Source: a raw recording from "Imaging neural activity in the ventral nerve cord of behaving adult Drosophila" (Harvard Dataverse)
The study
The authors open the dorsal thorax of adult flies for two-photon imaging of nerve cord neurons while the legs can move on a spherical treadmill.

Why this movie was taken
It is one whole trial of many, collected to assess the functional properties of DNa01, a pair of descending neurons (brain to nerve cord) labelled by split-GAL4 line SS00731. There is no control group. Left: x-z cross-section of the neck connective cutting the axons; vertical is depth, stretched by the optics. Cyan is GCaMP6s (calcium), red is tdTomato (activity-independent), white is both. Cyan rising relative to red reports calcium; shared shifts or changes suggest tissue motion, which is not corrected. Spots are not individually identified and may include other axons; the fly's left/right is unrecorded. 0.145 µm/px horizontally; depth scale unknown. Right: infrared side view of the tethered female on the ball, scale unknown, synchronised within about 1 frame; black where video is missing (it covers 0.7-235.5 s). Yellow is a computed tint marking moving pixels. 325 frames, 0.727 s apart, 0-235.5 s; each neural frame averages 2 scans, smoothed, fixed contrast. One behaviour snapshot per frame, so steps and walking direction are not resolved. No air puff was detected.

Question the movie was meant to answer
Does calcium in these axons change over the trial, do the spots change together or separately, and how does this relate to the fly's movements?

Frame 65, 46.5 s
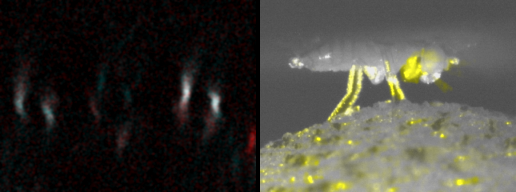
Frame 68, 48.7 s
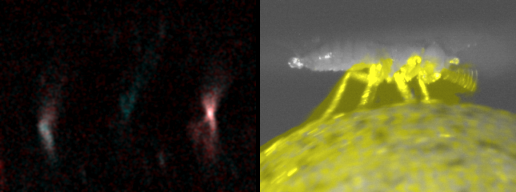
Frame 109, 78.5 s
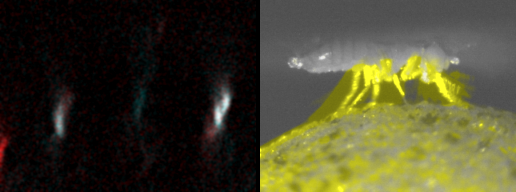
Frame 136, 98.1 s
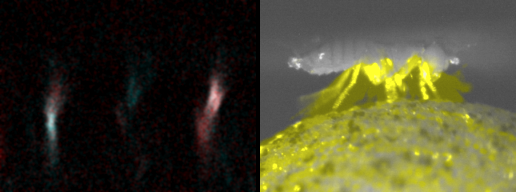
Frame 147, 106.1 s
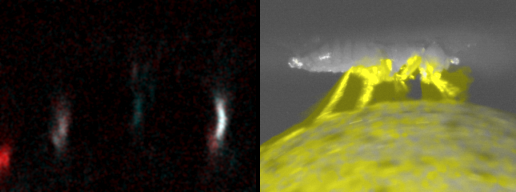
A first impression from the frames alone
The tdTomato-only edge structure seems to be one of a mirror-image pair. Seen: the notes describe one tdTomato-only structure, on the partner's side. When the connective is displaced toward the partner's side (46.5, 226.8 and 235.5 s), a similar tdTomato-only structure enters at the opposite edge. Judged against the 24 µm axon spacing, each lies roughly 8-10 µm lateral to its neighbouring outer profile (partner's side best seen at 218.8 s, other side at 226.8 s), and both lie deeper. Neither shows clear GCaMP6s, even during vigorous movement. Inference: this could be a second bilateral axon pair in the line that stays silent all trial. The likely DNa01 axons themselves become nearly this tdTomato-dominated at the standstill, so low calcium alone could give that look. Alternatives are cells with very little GCaMP6s, or paired red-autofluorescent tissue. It also bears on which pair is DNa01.

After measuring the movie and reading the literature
Red-only paired structures flank the DNa01 axons
In all three flies examined, a structure at each outer edge of the neck nerve bundle glows with the red marker but shows only a small, nearly constant green signal, lower than that of the presumed DNa01 axons at their dimmest, so low calcium alone does not easily explain it.

What cannot be tested comes first: no fly here lacks tdTomato or the driver, and none was traced anatomically, so the identity of these structures stays open.

The neck sections show two bright profiles, presumably left and right DNa01, whose green calcium signal changes against the red marker. The first reader noticed a red-only structure at one edge and suspected a partner at the other. That is confirmed. In the main movie one is usually at the left edge, and its partner is clear in only eight frames. The main movie alone could not rule out one structure seen twice. Two other flies do: both sides share the field in 276 of 300 and 290 of 350 frames. The pair occurs in 3 of 3 flies, across four movies.

Symmetry is approximate. Lateral distances are about 8.0 and 8.1 µm in fly 4 (the second from its other trial), 9.0 and 10.8 in fly 1, but 11.0 and 6.2 in fly 2; depths differ between sides. The total span is 37-39 µm each time. Averaging two scans doubles moving profiles and widens the scatter, but does not create the pair, which is also seen in undoubled frames.

The proposed cause is weaker. The reader argued that DNa01 becomes nearly as red at standstill, so low calcium might explain the pair. At equal red brightness, the darkest DNa01-like frames reach green/red 0.18-0.28 here and 0.26-0.49 elsewhere; the edge pair stays at 0.03-0.10. Across usable structure-frames, 17 of 1,598 exceeded the DNa01-like first percentile, none consecutive; by eye, all 17 are another profile moved into the measuring zone. In the main movie it was 0 of 247.

Evidence that does not fit neatly: the ratio rises with red brightness in three movies, and in fly 2 and partly fly 1 it falls slightly when DNa01-like calcium is high. Clipping and background subtraction could do this; I did not prove it. A third of pixels are at zero, so a trace of GCaMP6s may be hidden.

I infer tdTomato with little GCaMP6s (about 50%) or red-autofluorescent tissue (about 30%). Axon-like width, 0.83-1.04 µm, mildly favours a neurite. A silent second axon pair remains possible (about 12-15%).

The nearest paper opened, PMC12279373, reports off-target ascending neurons in this driver line. The source paper chose regions from the GCaMP6s image, so a red-only pair would be passed over. What remains new is the pair's position and constant low green. The practical point is modest: the outermost red pair should not be taken for DNa01, nor its lack of green scored as silence.

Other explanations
1. Silent second axon pair with ordinary reporters (first reader), about 15%. For: SS00731 has off-target ascending neurons and occasionally two DNs per hemisphere (PMC12279373); red width 0.83-1.04 µm, as narrow as the axons (1.0-1.3 µm). Against: at matched red, G/R is 2-8 times below the DNa01-like profiles in their darkest frames, and no event survived inspection. Silent only in spontaneous behaviour; no air puff was given.
2. tdTomato with little GCaMP6s: off-target cells with unequal reporters, or leak of UAS-tdTomato, about 50%. For: same place in 3 of 3 flies, no green dynamics; driver-independent tdTomato exists for another reporter (PMC13371488). Against: no leak data found for this UAS line; inferred, not tested.
3. Red-autofluorescent paired tissue (trachea, sheath, muscle or cuticle), about 30%. For: lateral margin, near-constant span. Against: axon-like width; autofluorescence often includes green (general knowledge). Bleaching is uninformative: first/last-third red sum 0.84-1.43 with field-of-view changes.
4. Scan-edge, wrap-around or two-scan averaging artefact, under 2%. Against: both lie inside the field in fly 2 in undoubled frames.
5. One structure seen twice, under 1%. Against: both visible in the same frame in two flies. In the main movie alone this was not excluded.

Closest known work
Nearest: PMC12279373 (opened, passages). Same: the driver SS00731, with reproducible off-target superior brain, ascending and prothoracic neurons, and occasionally two DNs per hemisphere. Differs: GFP/GtACR anatomy. Left as new: a bilateral red-only lateral pair in living neck sections, with measured position and green/red; its identity is not established.
PMC6019073 (opened, passages): source of the line; split lines graded for background cell types; expression varies slightly with reporter. No such pair in the passages.
PMC13371488 (opened, passages): driver-independent lexAop-tdTomato.nls in proventriculus. Same: red reporter without driver. Differs: other reporter and tissue.
PMC12778575 (opened, passages): DNa01 imaging with the same split halves, CyRFP1 and jGCaMP7s; not mentioned.
PMC10076225 and PMC9605690 (opened, passages): similar neck sections; the latter lists GCaMP6s attP40; UAS-tdTom.S, possibly but not certainly the stock used here. Not mentioned in the passages.
PMC6197219 (opened, passages): source; not mentioned.

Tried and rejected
Choosing edge structures by low green was avoided for ratios; blobs were chosen by red and position. The offset maps in checks did select red-dominant pixels, so they give position only. A check crashed and was replaced by a check. The 'lowDN' frames in a check were hand-picked from a check's minima. High edge values in a check (e.g. main frames 65, 73, 99) went away under the stricter rule; the 17 remaining in other movies were inspected. The fly 4 second-trial left category (13 frames, 7 above threshold) was left out because DNa01-like profiles contaminate it. One fly 1 DNa01-like value of 0.08 overlaps the edge range; frame 97 shows a shifted, doubled pair that probably caused it, but I did not confirm the frame. Exact mirror symmetry was rejected: fly 2 is 11.0 vs 6.2 µm, midpoint off 2.4 µm; fly 1 is 9.0 vs 10.8 µm. Fly 2's doublet test used only 49 of 300 frames, with median spacing mismatch 3 px against 6 px shuffled.

